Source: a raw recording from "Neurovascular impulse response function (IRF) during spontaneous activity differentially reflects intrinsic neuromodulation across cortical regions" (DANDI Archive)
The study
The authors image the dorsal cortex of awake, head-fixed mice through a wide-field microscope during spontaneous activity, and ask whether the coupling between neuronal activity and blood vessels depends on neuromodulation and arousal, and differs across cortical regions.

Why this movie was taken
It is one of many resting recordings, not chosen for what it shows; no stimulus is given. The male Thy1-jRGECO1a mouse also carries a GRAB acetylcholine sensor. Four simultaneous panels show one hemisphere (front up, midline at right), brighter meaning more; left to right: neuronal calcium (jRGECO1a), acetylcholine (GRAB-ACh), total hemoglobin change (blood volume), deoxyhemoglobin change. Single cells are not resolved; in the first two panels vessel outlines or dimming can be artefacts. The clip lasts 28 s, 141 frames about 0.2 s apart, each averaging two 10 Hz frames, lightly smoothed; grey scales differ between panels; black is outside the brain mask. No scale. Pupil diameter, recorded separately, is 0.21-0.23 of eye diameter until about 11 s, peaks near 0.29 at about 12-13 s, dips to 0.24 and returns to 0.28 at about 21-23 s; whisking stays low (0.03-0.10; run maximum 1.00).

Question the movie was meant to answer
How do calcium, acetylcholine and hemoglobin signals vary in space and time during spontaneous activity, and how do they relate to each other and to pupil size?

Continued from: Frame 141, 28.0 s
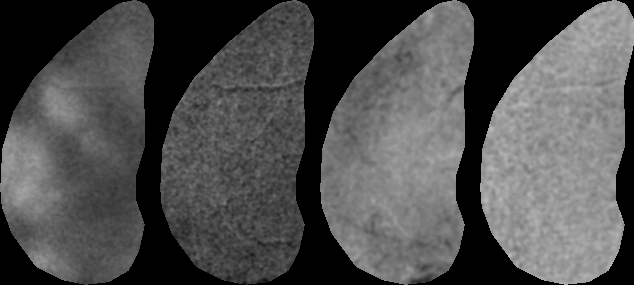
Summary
In resting cortex, Thy1 neurons fire in recurring local bursts, cholinergic axons can add a diffuse arousal signal, and arterioles adjust blood flow about a second later. In this clip, firing repeatedly swung between a medial block including probable somatosensory cortex (2.0, 6.2, 7.8, 12.2, 15.8, 20.0, 21.8, 24.0, 27.0 s) and the lateral margin (0, 2.9, 10.2, 13.4, 16.8, 19.4, 22.4, 25.0, 28.0 s). Recently active territory often fell silent, probably through inhibition or adaptation.

At 11.2-11.6 s, as the pupil dilated, calcium and acetylcholine rose across the hemisphere. The medial block at 12.2 s was followed by the clearest vascular response: branching vessels and then tissue filled until about 13.2 s, deoxyhemoglobin stayed low, and both largely reversed by 15 s. A smaller medial response accompanied the 15.8 s burst. The second pupil peak, at 21-23 s, again came with high acetylcholine and medial firing but no blood-volume surge. After each of these two phases blood volume fell to about 2 uM below baseline across the hemisphere (17.4, 23.4 s), and deoxyhemoglobin peaked about a second later (18.2, 24.0 s). The clip ended in lateral firing with low acetylcholine.

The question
This movie answers it partly. Calcium is regional and changes within 0.2-0.6 s; acetylcholine is broad but strongest medially; blood volume has a shared part and a slower local part; deoxyhemoglobin changes almost evenly. With the shared part removed, local blood volume follows local calcium by about a second in medial and lateral cortex alike. The medial response is largest (12.2-13.2 s), but lateral and central cortex gained blood volume at 15.0-15.4 and 20.2-20.4 s, after lateral bursts. Other lateral bursts (16.8, 22.8, 25.0 s) gained none, two of them during broad falls. Acetylcholine was high at both pupil peaks (12.2, 21.2 s), yet it jumped with the pupil near 0.24 (20.0 s) and was low while the pupil stayed at 0.26-0.28 (17.4, 23.6 s). Two pupil events cannot establish that arousal changes coupling. Movement, calcium crosstalk and residual absorption obscure timing.

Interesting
1. Medial and lateral cortex alternate, lateral firing tending to follow medial firing by 0.6-0.8 s (lagged correlation about 0.4) and leaving sharp-edged quiet zones. Spreading activity, competing networks or post-burst inhibition could explain this. The order is fairly sure in this clip; two of three other recordings showed a similar lag, nearer 0.4 s. Interneuron imaging or silencing one region would test the mechanism.

2. Lateral hyperemia is smaller than medial and easily hidden by shared swings. Medial bursts were also stronger and longer, so weaker lateral coupling is not shown. Confidence is low to moderate. In visual cortex too, hemodynamics split into local and pupil-linked global parts (PMC4922613). Region-by-region response fits with matched sensory or optogenetic activation would test it.

3. Acetylcholine mirrors deoxyhemoglobin after 11 s (correlation -0.85; low at 18.2 and 24.0 s) but not before (-0.07), and it tracks local calcium almost without delay, by roughly 0.1-0.2% per 1%. In such a microscope jRGECO1a supplies about 3-9% of the light in the acetylcholine channel (PMC11177117), so crosstalk probably explains part of that, and local release could supply the rest. The jumps at 20.0 and 27.0 s also reached frontal and lateral cortex without calcium rises, so a diffuse signal exists, from release or movement. An acetylcholine-insensitive GRAB control and cholinergic-axon imaging would separate these.

